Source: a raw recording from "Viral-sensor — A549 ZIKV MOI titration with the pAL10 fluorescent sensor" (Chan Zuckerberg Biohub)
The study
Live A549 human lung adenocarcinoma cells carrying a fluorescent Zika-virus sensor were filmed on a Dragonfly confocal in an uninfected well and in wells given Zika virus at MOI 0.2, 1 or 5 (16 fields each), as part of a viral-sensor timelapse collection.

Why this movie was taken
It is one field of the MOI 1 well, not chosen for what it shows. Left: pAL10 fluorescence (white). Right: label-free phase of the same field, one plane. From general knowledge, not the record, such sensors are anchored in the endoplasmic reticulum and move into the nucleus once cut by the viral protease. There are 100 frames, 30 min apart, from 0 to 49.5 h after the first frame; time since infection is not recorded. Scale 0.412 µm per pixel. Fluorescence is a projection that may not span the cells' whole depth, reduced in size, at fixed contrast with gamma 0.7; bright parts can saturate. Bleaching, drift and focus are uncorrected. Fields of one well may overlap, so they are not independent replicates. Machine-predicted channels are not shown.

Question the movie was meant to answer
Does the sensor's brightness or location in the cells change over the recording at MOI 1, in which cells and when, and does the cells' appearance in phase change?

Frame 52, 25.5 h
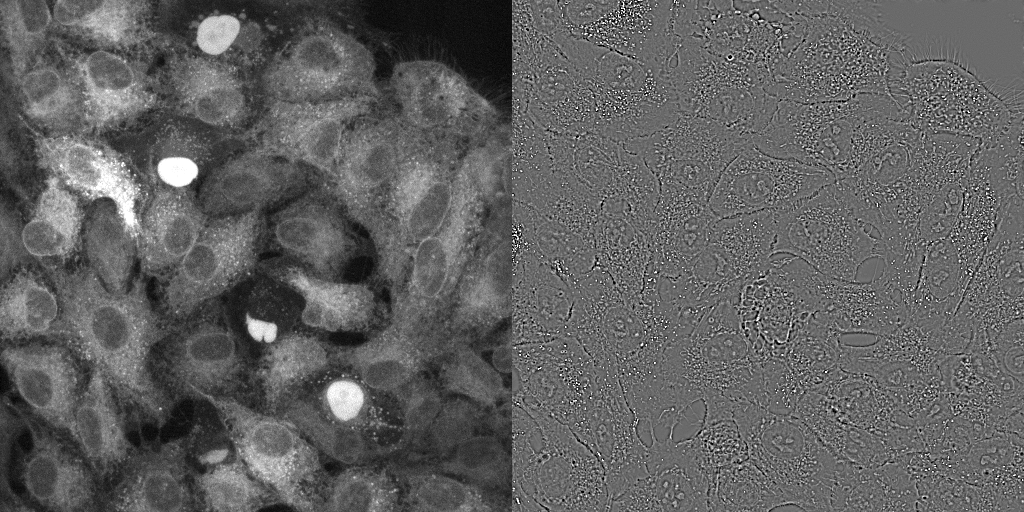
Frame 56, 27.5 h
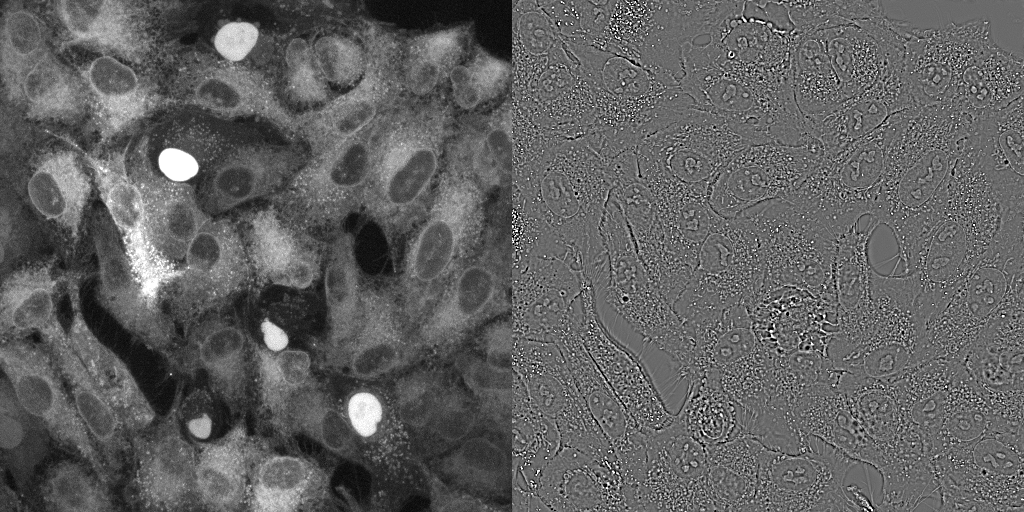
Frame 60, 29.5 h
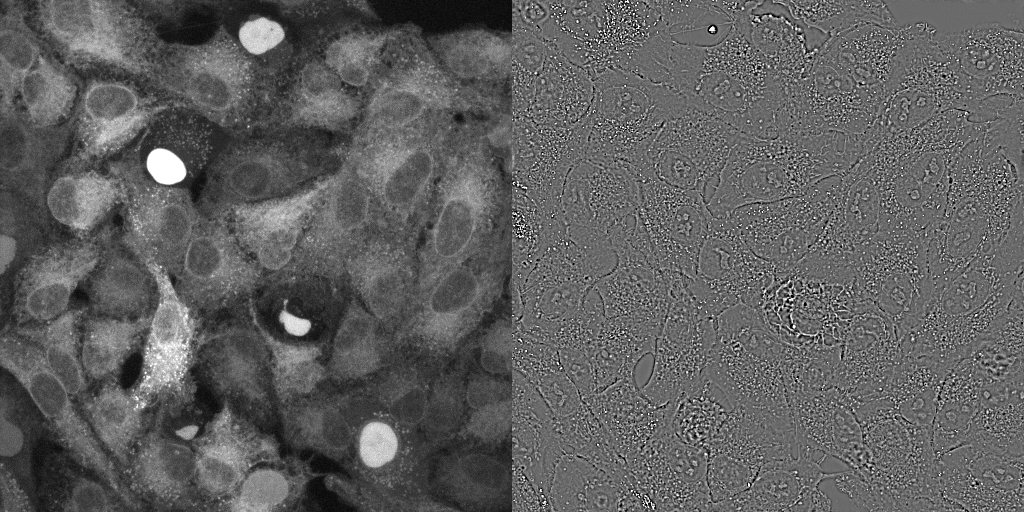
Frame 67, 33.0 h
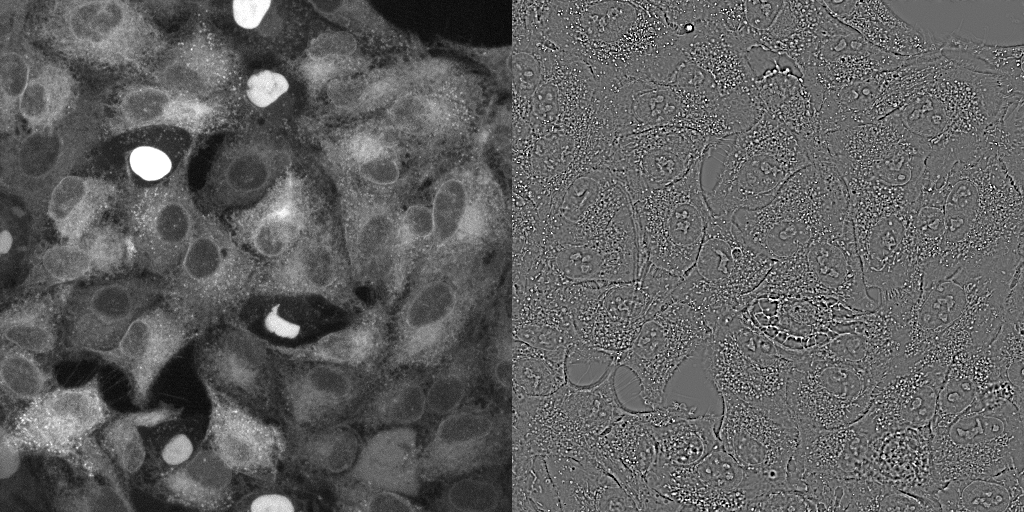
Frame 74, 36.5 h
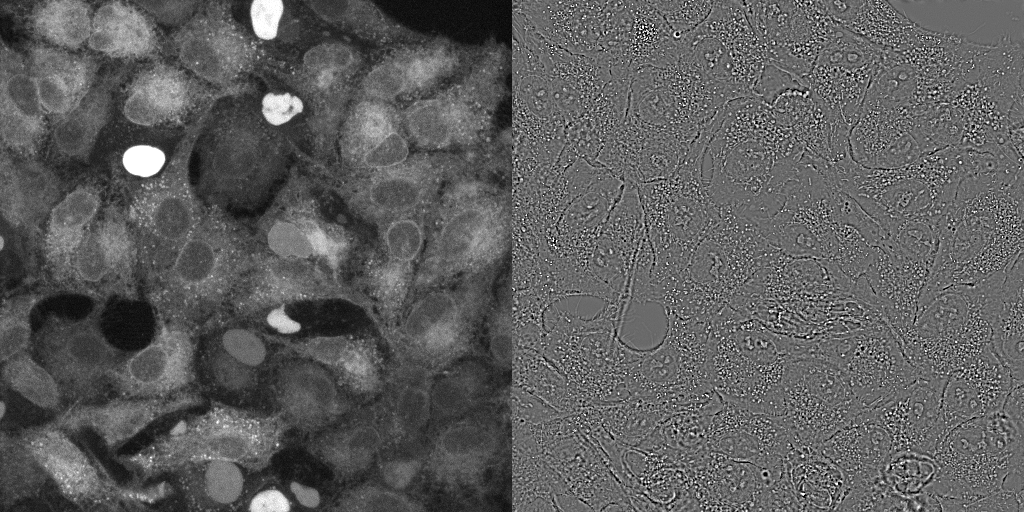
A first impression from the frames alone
A star-like bright ER focus and a lobed nucleus precede sensor release by hours. Seen: around 28 h an interior cell here has a bright juxtanuclear sensor patch with radiating strands. At 32.5-35 h a compact bright patch sits against a lobed nucleus that is still darker than its ER. By 36-36.5 h the nucleus is smoothly filled and the patch lies beside it. I treat this as one cell from 28 h, but that link needs tracking. Known: flaviviruses gather ER membranes beside the nucleus into replication compartments that can indent it. Inference: the uncut sensor may show ER remodelling before enough substrate is cut to fill the nucleus, giving an earlier readout than nuclear signal. Some other cells had one-sided ER caps at 12-14 h without clear conversion, so specificity is unproven.

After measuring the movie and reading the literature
ER clump beside nucleus precedes Zika sensor release
In one Zika-infected field, 6 of 7 traced cells showed a compact clump of membrane-bound sensor beside the nucleus before cut sensor visibly filled the nucleus, but none of 6 traced cells in three other infected fields showed it strongly, and what the clump contains was not tested.

What could not be shown comes first. No stain for viral RNA or protein exists here, so the content of the focus is untested, and the strong form did not repeat in three other infected movies (0 of 6 converters).

What is seen is clear in the one cell reported. Before cutting, the sensor marks ER membrane (general knowledge, not the record). The cell is a daughter of a division at 24-24.5 h and can be followed from about 25 h to 39.5 h. Its nucleus is already lobed at 25.5 h. Its ER is bright but broad at 28-30.5 h (160-190 µm²), and tightens beside the nucleus from about 32 h to 36-61 µm² at 33-34.5 h. The nucleus stays within a noisy baseline until 36.0 h, edges above it at 36.5 h and is clearly brighter at 37.0 h, while the focus dims. The lead is thus about 4.5-5 h, not 8 h. Lobing comes before the focus and, in this cell, is more simply a remnant of division.

In the same field, a strong focus beside a still-dark nucleus was scored in 6 of 7 traced converters, including this cell and a probable sister, against 0 of 14 uninfected nuclei and 0 of 10 nuclei of this field unconverted when sampled. Perinuclear unevenness was higher in all 13 converters (1.78) than in controls (1.48) or those ten (1.46), yet two strong cells scored no higher than controls. I had seen converters before scoring, frames were chosen by eye, and the ten were not followed to the end. One of them, with a large dim ER body, was still unconverted at 49.5 h. An automatic patch count separated nothing and also missed the known focus.

Could the image processing have made it? Gamma was undone and saturation was slight. The projection could add brightness where a cell is thick, and ER above the nucleus could hide early release; neither is excluded. It does not easily explain signal passing from focus to nucleus in the same cell.

The best account is the known gathering of ER into a perinuclear flavivirus replication compartment. Live imaging of ZIKV-infected cells has shown such bodies, of similar size and with dsRNA (PMC10754076), and a dengue reporter has shown perinuclear ER intensity rising with nuclear release (PMC9640912). What remains new is only the order of events in a one-colour sensor, in one field. Scoring all fields blind, aligned to release, with NS3 or dsRNA stain, would decide it.

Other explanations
1. Cell thickness, recent rounding or a retracting tail (about 20% as main cause). FOR: broad bright patch at 28-31 h in a recently divided cell, with a tail at 31-32.5 h; single-channel projection. AGAINST: the patch tightens in a cell within a confluent layer, stays beside the nucleus through release and loses signal as the nucleus gains it; other converters show it without an obvious tail.
2. Ordinary centrosomal or post-mitotic ER cap (about 15%). FOR: one-sided caps in early cells at 12.5-13.5 h and one weak cap among 14 control nuclei. AGAINST: no strong cap among those 14.
3. For the lobed nucleus only: left by the preceding division rather than by viral indentation (about 60% in this cell). FOR: lobes seen 1-1.5 h after division, about 6 h before the compact focus. AGAINST: another converter shows lobes facing its focus without a division in its strip; several converted nuclei look indented around a dim body.
4. Cutting starts earlier, hidden by overlying ER and baseline scatter. Not excluded; the lead is for visible filling only.
5. Gamma, saturation, drift or identity swap: unlikely.

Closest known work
Nearest: PMC10754076 (opened, passages only). Live STED/SIM of an ER marker in ZIKV-infected cells: ER clusters grow, merge and converge into bright perinuclear main replication compartments (50-300 µm²) carrying NS proteins and dsRNA, in >80% of infected cells at 32 hpi. Same: perinuclear ER concentration of similar size. Differs: no protease reporter in the passages read, hence no timing against release.
PMC9640912 (opened, passages and Results/Discussion). FlavER: ER-anchored, protease-released nuclear reporter plus ER marker, live in DENV-infected U2OS cells; nuclear signal from about 8 hpi, perinuclear ER intensity correlated with it. Same: both readouts live in single cells. Differs: correlation, not a compact focus before release.
PMC13517270 (opened, passages only): ZIKV turns ER into a toroidal compartment beside the nucleus; NS3 alone suffices for a similar structure.
Not opened, abstracts only: PMC7708840 (dense central ER matrices in ZIKV), PMC11203561 and PMC7600424, related translocation reporters.
Left as new: only the order, compact focus then visible release, in single cells with a one-colour sensor.

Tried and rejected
Went against the reading:
- Automatic bright-patch count: main 4.5-5.8, other infected 1.6-7.7, controls 2.2-7.6 per unit area; no separation. It is also unvalidated: its mask dropped the known focus below threshold (0.55) in frames 68 and 70 (0.548, 0.446), so it neither supports nor refutes.
- 0 of 6 strong foci in converters of other infected movies.
- Annulus measure: 1.50 in the focal cell and 1.39 in another strong cell; highest control 1.68.
- A neighbour with a large dim ER body beside its nucleus from about 33.5 h, unconverted at 49.5 h. I scored this cell as no strong focus (item 39), so it counts among the 10; if scored as a focus, that group is 1 of 10.
Limits of the comparison: the pre-release frame was picked by eye, not aligned to onset; the 10 main-field nuclei were not followed to the end; 36 of 73 tiles were unscorable; one main converter without a focus (item 61) may be a tracking error, as its traced position moved far; template tracking lost several cells.
Discarded: first focus measurement, which landed at its search edge; first shuffled sheet, only 3 controls.
Probable sister has a focus and converts about 38.5 h, but its link through frames 60-66 is uncertain.

